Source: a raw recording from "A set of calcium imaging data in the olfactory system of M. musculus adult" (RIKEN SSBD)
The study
The authors use in vivo two-photon GCaMP imaging at several levels of the adult mouse olfactory system, comparing activity during nasal airflow and during odors at several dilutions.

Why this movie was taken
It is one trial of a concentration series with amyl acetate, ethyl hexanoate and blank trials, collected to compare odors and dilutions; it was not picked for what it shows. The mouse is alive and tracheotomized, with artificial sniffing (one cycle per 0.6 s, inferred). Odor: ethyl hexanoate 1:2700 (inferred from the file label). GCaMP3 reports calcium in mitral/tufted cells of the olfactory bulb (dendrites in glomeruli, inferred). Both panels show the same 445 x 24 µm strip, 0.66 µm per pixel. Top: fluorescence in gray, lightly smoothed. Bottom: dF/F against the 48-53 s mean, blurred by 4 µm: black no change, red +30%, yellow +80%, white +150% or more, blue -25%, cyan -50%. 206 frames, 0.107 s apart, each the mean of 3 scans, cover 48.0-69.9 s of a 73 s recording. Stimulus times are not recorded; odor onset near 55 s is inferred from sampled trials of the series. There is no motion or bleaching correction, so movement or focus drift can also change dF/F.

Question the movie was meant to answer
Does fluorescence in the strip change around the time of odor delivery, and if so where, when and in which direction?

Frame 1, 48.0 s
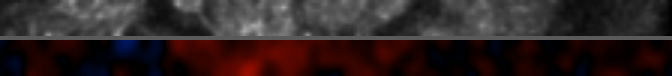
The strip crosses the glomerular layer of a living mouse's olfactory bulb, where mitral and tufted cells carrying GCaMP3 spread their dendritic tufts. Several rounded patches of bright neuropil, probably separate glomeruli, are divided by darker gaps that likely hold unlabelled periglomerular cells or vessels. In the mouse generally, sensory neurons expressing the same odorant receptor converge on a glomerulus and release glutamate there. This depolarizes the tufts, lets calcium in and brightens GCaMP3, while local interneurons restrain both the sensory terminals and the mitral/tufted cells. Each glomerulus can therefore be excited, inhibited or left unchanged, and the trial asks which of these dilute ethyl hexanoate does here, with onset inferred near 55 s.

For now the system should be in its pre-odor state, but it is not silent. Calcium in the left-of-centre glomerulus sits about 10% above its 48–53 s mean, locally up to 20%, and the middle glomerulus about 5% above; the far-left and right-hand ones stay close to theirs. Artificial sniffing probably drives some of this: nasal airflow helps sustain basal activity in mouse glomeruli (PMC13116878). Spontaneous bursting of mitral/tufted cells is another possibility. The small decrease lies mostly over a dim gap, where low baseline fluorescence makes dF/F unreliable. One frame cannot show whether the elevation follows the sniff cycle.

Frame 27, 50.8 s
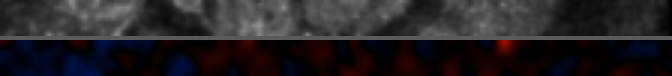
The bulb is at baseline, but its glomeruli beat steadily: mitral/tufted calcium rises and falls by about 5% around its mean every 0.6 s, the inferred sniff period. The left-of-centre glomerulus peaks at 48.5, 49.2, 49.7 and 50.4 s and dips between, including at 49.4 s, and the middle one beats almost in step with it. Airflow-driven sensory input explains such regular timing better than random bursting. GCaMP3's slow decay blunts the rhythm without hiding it.

The far-left glomerulus keeps the same period but peaks about 0.2 s later, a third of a cycle, so it is low at 48.4 and 50.4 s and raised at 49.4 s. In other work, mitral/tufted cells prefer different phases of respiration (PMC6367436), partly through local inhibition, and that could be happening here. The tissue shows no sniff-locked sideways shift larger than about 0.1 µm, so sideways movement is unlikely to produce this, although small focus changes remain possible. The small hot spot in the right-hand glomerulus appears only now and may be noise.

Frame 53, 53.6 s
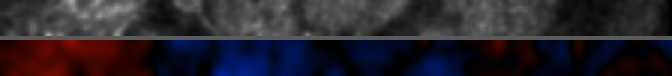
The bulb is still showing baseline activity, and the far-left glomerulus keeps the sniff rhythm. Its mitral/tufted calcium peaks at 51.1, 51.7, 52.3, 52.9 and 53.6 s, one beat every 0.6 s, with highs of about 7–9% above its mean at 51.7, 52.9 and 53.6 s and lows of 7–10% below it between. The whole tuft brightens and dims together with its texture in place, and the period matches the inferred artificial sniff, so airflow-timed sensory input probably drives it. Small focus shifts are not excluded.

The left-of-centre glomerulus carries the same beat on a slowly sinking level, from about its mean to roughly 5% below it by 53 s, perhaps through weaker drive, bleaching or slow drift. It leads the far-left glomerulus by about a third of a cycle, so the two can both be low, as at 52.6 s, without being opposite. The right-hand hot spot vanished by 51.2 s, which supports noise. No sustained change suggests odor has arrived.

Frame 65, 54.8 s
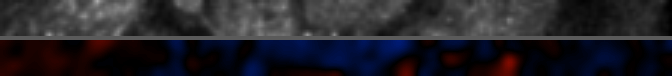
The bulb is still in its baseline state at the edge of the inferred odor onset, and no glomerulus has settled at a new calcium level. The middle glomerulus shows the sniff coupling clearly: it is low at 53.6, 54.2 and 54.8 s and higher at 53.9 and 54.4 s, continuing the 0.6 s beat it has kept since the start. Airflow-evoked sensory input probably does this, with swings of around 10% from low to high.

The far-left glomerulus follows the same cycle about 0.2 s later, high at 53.6 and 54.1 s, about 7% below its mean at 54.4 s and slightly raised again now. Its rapid falls recur on every beat, so they belong to the rhythm and need no separate tissue movement. The left-of-centre glomerulus reaches about 10% below its mean at 54.2–54.3 s and has drifted back toward it, so this deeper trough was not lasting suppression. A small spot in the right-hand glomerulus flashed at 53.8 s and reappears now in nearly the same place. This weakens a pure-noise reading, but its disappearance by 54.0 s is too quick for ordinary calcium decay.

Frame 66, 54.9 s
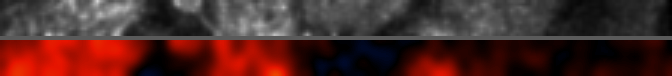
Excitation has reached some glomeruli and not others, very likely the start of the odor response. Within about 0.1 s, calcium rises to roughly 20–25% above baseline in the mitral/tufted tufts of the far-left and left-of-centre glomeruli. The small round structure between them, perhaps a tufted cell body or a lobe of neuropil, rises by about 17%. Their neuropil brightens with its texture in place, which argues against movement as the main cause, and the step exceeds the earlier sniff-timed swings of about 5% around the mean.

The middle glomerulus only returns to about its mean. A compact patch at the strip's border, next to the right-hand glomerulus, rises by about 20–25% too, while that glomerulus itself gains only about 5% and its earlier flashing spot has faded. This unevenness suggests that ethyl hexanoate activates only some receptor types, whose sensory terminals probably release glutamate together on the first odor-laden sniff. GCaMP3 can rise this quickly to a synchronous burst. A strong airflow-driven burst remains possible until the rise proves sustained.

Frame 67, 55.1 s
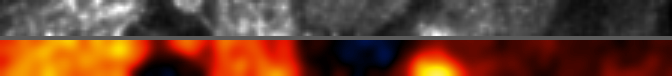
The odor response is building, and the strip is separating into strongly driven glomeruli and weakly driven or unmoved ones. Calcium in the far-left glomerulus roughly doubles its rise since the previous frame, to about 60% above baseline. The left-of-centre glomerulus and the small round structure between them reach about 40%. Spiking and glutamate-driven calcium entry in the tufts are probably outpacing clearance, and GCaMP3's binding kinetics also spread the climb. This exceeds any baseline swing and makes an ordinary airflow burst less likely.

The steepest rise is in the compact patch at the strip's border, now about 80–100% above baseline. The right-hand glomerulus beside it gains only about 10%, so the patch is probably separate: the margin of another glomerulus lying mostly outside the strip, or a tufted cell body. In amyl acetate trials of this series the pair reverses, with the right-hand glomerulus strongly driven and the patch not, which fits two units with different receptors.

The middle glomerulus stays about 2% below its mean at the moment its steady 0.6 s beat should have lifted it. The missing beat hints that inhibition, or a loss of its airflow drive, has begun. Such unequal changes argue against a uniform focus shift.

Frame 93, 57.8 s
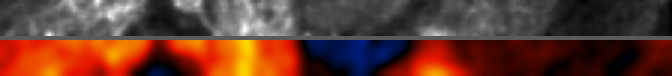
The odor response proves sustained, peaks early and begins to adapt, and each sniff drives its own burst. Mitral/tufted calcium in the far-left glomerulus peaks at 55.2, 55.7, 56.3, 56.9 and 57.5 s, highest at about 90% above baseline at 55.7 s, with each later peak lower. The present 40% is a trough between sniffs. The edge patch pulses in step, reaching about 130% at 55.7 s and 50% now. The left-of-centre glomerulus pulses far less: it plateaus at about 80% from 55.7 to 56.4 s and has declined to about 50%, with a central band still near 70%, so its dendrites are not equally active. Receptor adaptation or growing inhibition could cause the decline.

The middle glomerulus holds about 3–8% below its mean and its sniff rhythm almost disappears. It also goes quiet in the amyl acetate trials but keeps beating in the blank, so the odors themselves suppress it, probably through interneurons recruited by active glomeruli; reduced input from its own sensory neurons is an alternative. Strong lateral inhibition reaches most bulb output neurons from only a few neighbouring glomeruli (PMC6367436). The dim far-right margin pulses to 25–30%, but a blank trial raises it by about 15% too, so much of that is not odor-specific.

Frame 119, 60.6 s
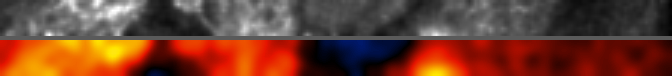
The odor response persists as a train of sniff-timed bursts. Mitral/tufted tufts in the far-left glomerulus peak about 60% above baseline at 58.1 and 58.8 s and about 55% at 59.3, 60.0 and 60.6 s, and fall to about 30–35% between. Every cycle of odor-laden air therefore renews the sensory drive, and after the early decline the response is nearly steady. The left-of-centre glomerulus sinks smoothly from about 50% to 35%, with only small pulses. Its central band still leads its flanks, about 45% against 33%, though by less than before. Its flatter, more sustained signal suggests firing spread over more of the cycle, with local adaptation or inhibition lowering it.

The edge patch pulses in step with the far-left glomerulus, between about 45% and 80–100%. The right-hand glomerulus beats weakly and creeps up to about 17%, and the far-right margin pulses up to 15–20%. The strip shifts sideways far too little for movement to make these bursts. The middle glomerulus stays about 5–9% below baseline with almost no rhythm, consistent with lasting lateral inhibition.

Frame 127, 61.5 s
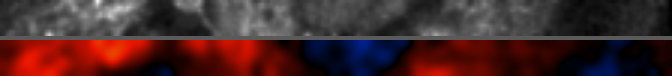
The active glomeruli complete what looks like their last odor-driven burst and then fall together, possibly the start of recovery. In the far-left glomerulus, mitral/tufted calcium drops to about 30% above baseline at 60.8 s, regains about 55% by 61.1 s, then falls steadily to about 25%. The edge patch follows the same course, from about 40% to 64% and down to 22%. The upstroke comes one 0.6 s cycle after the last, as expected of airflow-timed odor input.

The left-of-centre glomerulus follows with a smaller pulse, from about 30% to nearly 40%, then falls to about 15%, lower than in any earlier trough of the response. Its central band stays ahead of its flanks, whose far side is almost at baseline. Odor ending would explain this shared fall, but a missed or weaker sniff could too. It takes several tenths of a second, compatible with calcium clearance and slow GCaMP3 unbinding. The far-right margin slips just below baseline. The middle glomerulus stays about 6% low, so its suppression has not lifted.

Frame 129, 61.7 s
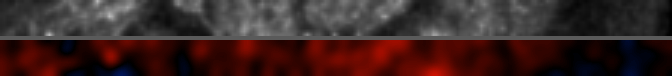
The bulb is switching state: the middle glomerulus escapes its long suppression just as the odor-driven glomeruli lose most of their remaining excitation. In about 0.2 s, calcium in its mitral/tufted tufts climbs from roughly 6% below baseline to about 14% above it, and its neuropil brightens across the whole glomerulus. Meanwhile the far-left glomerulus falls from about 25% to 6%, and the left-of-centre one from 15% to about 8%. The edge patch stays near 20%.

The change comes one sniff cycle after the last odor burst, when the driven glomeruli should have fired again but do not, so odor offset explains it best. Falling sensory drive would also withdraw the lateral inhibition that active glomeruli recruit, letting airflow excite the released cells beyond their usual beat of about 5%. The other odor trials of this series show the same rise at the same moment and the blank does not, which ties it to odor ending rather than drift. Odor-off excitation of the glomerulus's own sensory neurons could also lift it.

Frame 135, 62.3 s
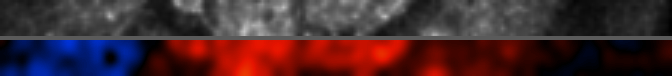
The two left glomeruli, co-active under odor, now part ways. Calcium in the far-left glomerulus's mitral/tufted tufts falls steadily through baseline to about 10% below it by 62.1 s and stays there. The left-of-centre and middle glomeruli sink to around baseline by 62.0 s, then jump together to roughly 25% above it by 62.3 s, with their texture in place. The edge patch peaks near 33% at 62.1 s and falls as they rise, so it now follows a different phase.

The middle glomerulus's two bursts, at 61.8 and 62.3 s, lie close to 0.6 s apart, fitting airflow-timed drive after odor loss. The previously excited left-of-centre glomerulus joins the second, so release from inhibition cannot be the whole cause, though it may enlarge both. The far-left undershoot could reflect adapted receptors that lost their airflow response, after-hyperpolarization, or inhibition from its now-active neighbours. The other ethyl hexanoate trial repeats it, while the blank and amyl acetate trials do not, so a local focus shift is an unlikely cause.

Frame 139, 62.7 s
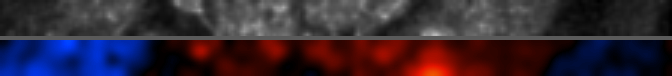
After odor drive wanes, the glomeruli fire in short, staggered bursts rather than together. Mitral/tufted calcium in the left-of-centre and middle glomeruli falls from about 25% above baseline to about 7% by 62.6 s, and the middle one turns upward to about 13% at 62.7 s. As they decay, the edge patch climbs to about 35% at 62.6 s, then eases. That is roughly 0.5 s after its previous peak, close to the inferred sniff period, and half a cycle away from its neighbours. Airflow-timed input with glomerulus-specific delays would explain this, and such opposite courses argue against a uniform focus shift.

The far-left glomerulus deepens slightly to about 15% below baseline and has almost lost its burst. It does not recover as its neighbours quiet, which weakens my suggestion that their activity inhibits it. Adapted receptors, after-hyperpolarization or slower inhibition fit better. The dim far-right margin also dips by about 4%, too little to interpret.

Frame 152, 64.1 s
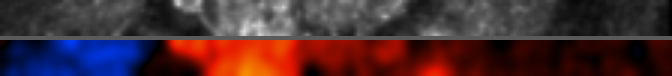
The left-of-centre glomerulus is now bursting rhythmically, and its bursts are growing. Calcium in its mitral/tufted tufts peaks at about 30% above baseline at 63.0 s, 34% at 63.6 s and 40% at 64.1 s, and falls to about 10% between. With the 25% burst at 62.3 s, the peaks lie 0.5–0.7 s apart, near the inferred sniff period, so airflow probably paces them. Lingering odor or recovery from inhibition could enlarge them.

The middle glomerulus joins on every beat, but more weakly each time, from about 23% at 63.0 s to 17% at 64.1 s. One glomerulus growing while its neighbour fades favours glomerulus-specific drive. The edge patch peaks at about 40–45% exactly in their troughs. The strip's sniff-locked sideways shift, about 0.1 µm at most, would change the patch by only about 2%, so this alternation more likely reflects a different firing phase than movement. The far-left glomerulus stays about 15% below baseline, almost without bursts.

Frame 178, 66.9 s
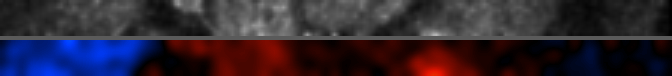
The post-odor bulb settles into a stable rhythm, with the left-of-centre glomerulus still bursting beside a persistently depressed far-left one. Calcium in the left-of-centre tufts peaks on every 0.6 s cycle, at about 42% above baseline at 64.8 s and 36–39% at 65.4, 65.9 and 66.6 s, and falls to about 10–15% between. Airflow-timed sensory input probably paces it. Its growth ended at 64.8 s and the beats are now level or slightly smaller.

The middle glomerulus follows weakly, in step, at about 10–17%. The edge patch keeps peaking at about 25–35% when the others are low. In this series it takes up this opposite phase only after ethyl hexanoate, not after amyl acetate or a blank, so a change in its own drive explains it better than rhythmic movement of the tissue. The far-left glomerulus stays about 15% below baseline, almost 5 s after its fall, which makes brief after-hyperpolarization less likely. Its sniff rhythm is also down to about a quarter of its pre-odor size, as expected if adapted receptors have lost their airflow drive; lasting inhibition remains plausible.

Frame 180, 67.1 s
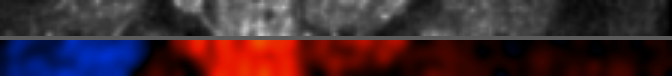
The left-of-centre glomerulus fires its next burst on schedule. Calcium in its mitral/tufted tufts climbs from about 12% above baseline through 19% to roughly 32% within 0.2 s. This comes about 0.6 s after the 66.6 s high and about five inferred sniff cycles after the one at 64.1 s, so airflow-timed sensory input still best explains the pacing. The middle glomerulus rises with it from about 4% to 14%, consistent with weaker drive.

The edge patch drops from about 25% to 8% over the same interval, and its bright structure at the strip's border almost disappears. The neighbouring tissue does not shift sideways enough to carry it out of the strip, so the patch has probably reached the trough of its own cycle, half a cycle away from its neighbours. A small focus change cannot be ruled out from one channel. The far-left glomerulus stays about 13–15% below baseline, only slightly shallower and with little burst, so its depression outlasts this cycle too.

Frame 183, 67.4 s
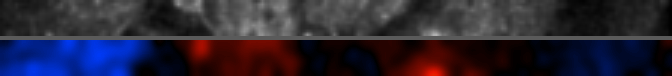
The left-of-centre glomerulus ends its burst and returns toward the trough of its cycle. Calcium in its mitral/tufted tufts declines step by step, from about 32% above baseline to 27%, 20% and then 9% within 0.3 s, while the middle glomerulus loses its weaker rise and reaches baseline. Sensory drive probably lapses between airflow pulses and calcium is cleared. This graded fall resembles those of the previous cycles, so movement need not explain it. The small round structure beside the left-of-centre glomerulus peaks about 0.1 s later and keeps about 15–20% at its near edge. In the other odor trials its response resembles that glomerulus's, so it may be a tufted cell or lobe belonging to it.

The edge patch recovers to about 20% as its neighbours fade, its bright structure reappearing at the strip's border. This repeated alternation fits a separate sniff phase for the patch. The far-left glomerulus sinks back to about 18% below baseline, with hardly any burst. The dim far-right margin slips slightly below baseline, too little to read as inhibition.

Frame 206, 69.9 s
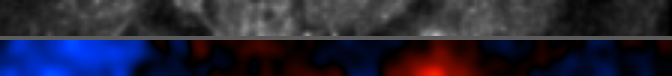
The recording ends with the left-of-centre glomerulus still cycling, but more weakly. Calcium in its mitral/tufted tufts peaks at about 29% above baseline at 67.8 s and 22–25% at 68.4, 68.9 and 69.6 s, and falls to about 3–5% at 68.1, 68.7 and 69.3 s and almost to baseline at 69.9 s, its lowest trough since about 62 s. These times keep the inferred 0.6 s cycle, so airflow-timed input remains the best explanation; the decline suggests that whatever strengthened its bursts after odor is fading.

The middle glomerulus, and faintly the far-right margin, rise on the same phase, while the edge patch is strong only in the troughs, at about 17–24%. Unequal beats of opposite sign, without a matching sideways shift of the tissue, fit glomerulus-specific sniff phases better than movement, though focus changes cannot be excluded.

The far-left glomerulus stays depressed, about 15–16% below baseline during its neighbours' highs and about 20% at the end. Lasting about 8 s after its odor response, this probably reflects adaptation that removed its airflow drive, or slow inhibition, rather than after-hyperpolarization.

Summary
In the olfactory bulb, sensory neurons excite mitral/tufted cells within glomeruli, while local interneurons restrain them. GCaMP3 reports the resulting calcium. From 48.0 to 54.8 s, several glomeruli beat by about 5% every 0.6 s, the inferred sniff period, the far-left one about 0.2 s after its neighbours. At 54.9 s, calcium in the far-left and left-of-centre glomeruli steps to roughly 20–25% above baseline, and by 55.7 s it reaches about 90% and 80%. A compact patch at the strip's edge reaches about 130%, while the right-hand glomerulus responds only weakly. The far-left glomerulus and the patch burst on every sniff; the left-of-centre one is smoother. The middle glomerulus instead holds about 3–9% below baseline and nearly loses its beat. The last odor burst peaks at 61.1 s. By 61.7 s the driven glomeruli have fallen and the middle one rises above baseline, probably as the odor ends. Afterwards the far-left glomerulus settles about 15–20% below baseline to 69.9 s, while its left-of-centre neighbour beats at 0.6 s, up to about 42% at 64.8 s and weaker at the end.

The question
Yes, fluorescence changes around the inferred odor onset. Between 54.8 and 54.9 s, the far-left and left-of-centre glomeruli and the edge patch brighten, and the rise is sustained over about ten sniffs, so a single airflow burst cannot explain it. The middle glomerulus moves slightly the opposite way until 61.5 s and rises at 61.7 s. The far-left glomerulus later falls below baseline. A blank trial of the same series keeps the baseline beat but shows none of these large changes; it does raise the far-right margin by about 15% and the patch by about 10%, so those parts are not odor-specific. Ethyl hexanoate at 1:8100 repeats the pattern at nearly the same size, whereas amyl acetate drives the right-hand glomerulus strongly and the far-left one weakly. Attribution to odor is therefore well supported, although stimulus times remain inferred and focus is uncorrected.

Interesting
First, the far-left glomerulus goes from strong excitation to a depression lasting about 8 s, and its sniff beat shrinks to about a quarter. Both ethyl hexanoate trials show this and the others do not, so I am confident of the dimming. Receptor adaptation that removes airflow drive is a good candidate, since bulb habituation after longer odor exposure reflects reduced peripheral input (PMC4585128); slow inhibition could also contribute. Imaging its sensory terminals would separate these.

Second, the middle glomerulus loses its beat during its neighbours' response and rebounds as they fall, in every odor trial examined. This suggests lateral inhibition followed by release, with moderate confidence; reduced input from its own sensory neurons is an alternative. Locally blocking GABA receptors, while also imaging the sensory terminals, would test it.

Third, after odor the left-of-centre glomerulus beats about twice as strongly as before, and more strongly still after amyl acetate, but not after a blank. Odor may leave its circuit more responsive to airflow, or odor may linger. The edge patch meanwhile takes up the opposite phase, only after ethyl hexanoate. Sideways tissue shifts are too small to explain either. Stopping or retiming nasal airflow after odor would show whether the beat follows it.

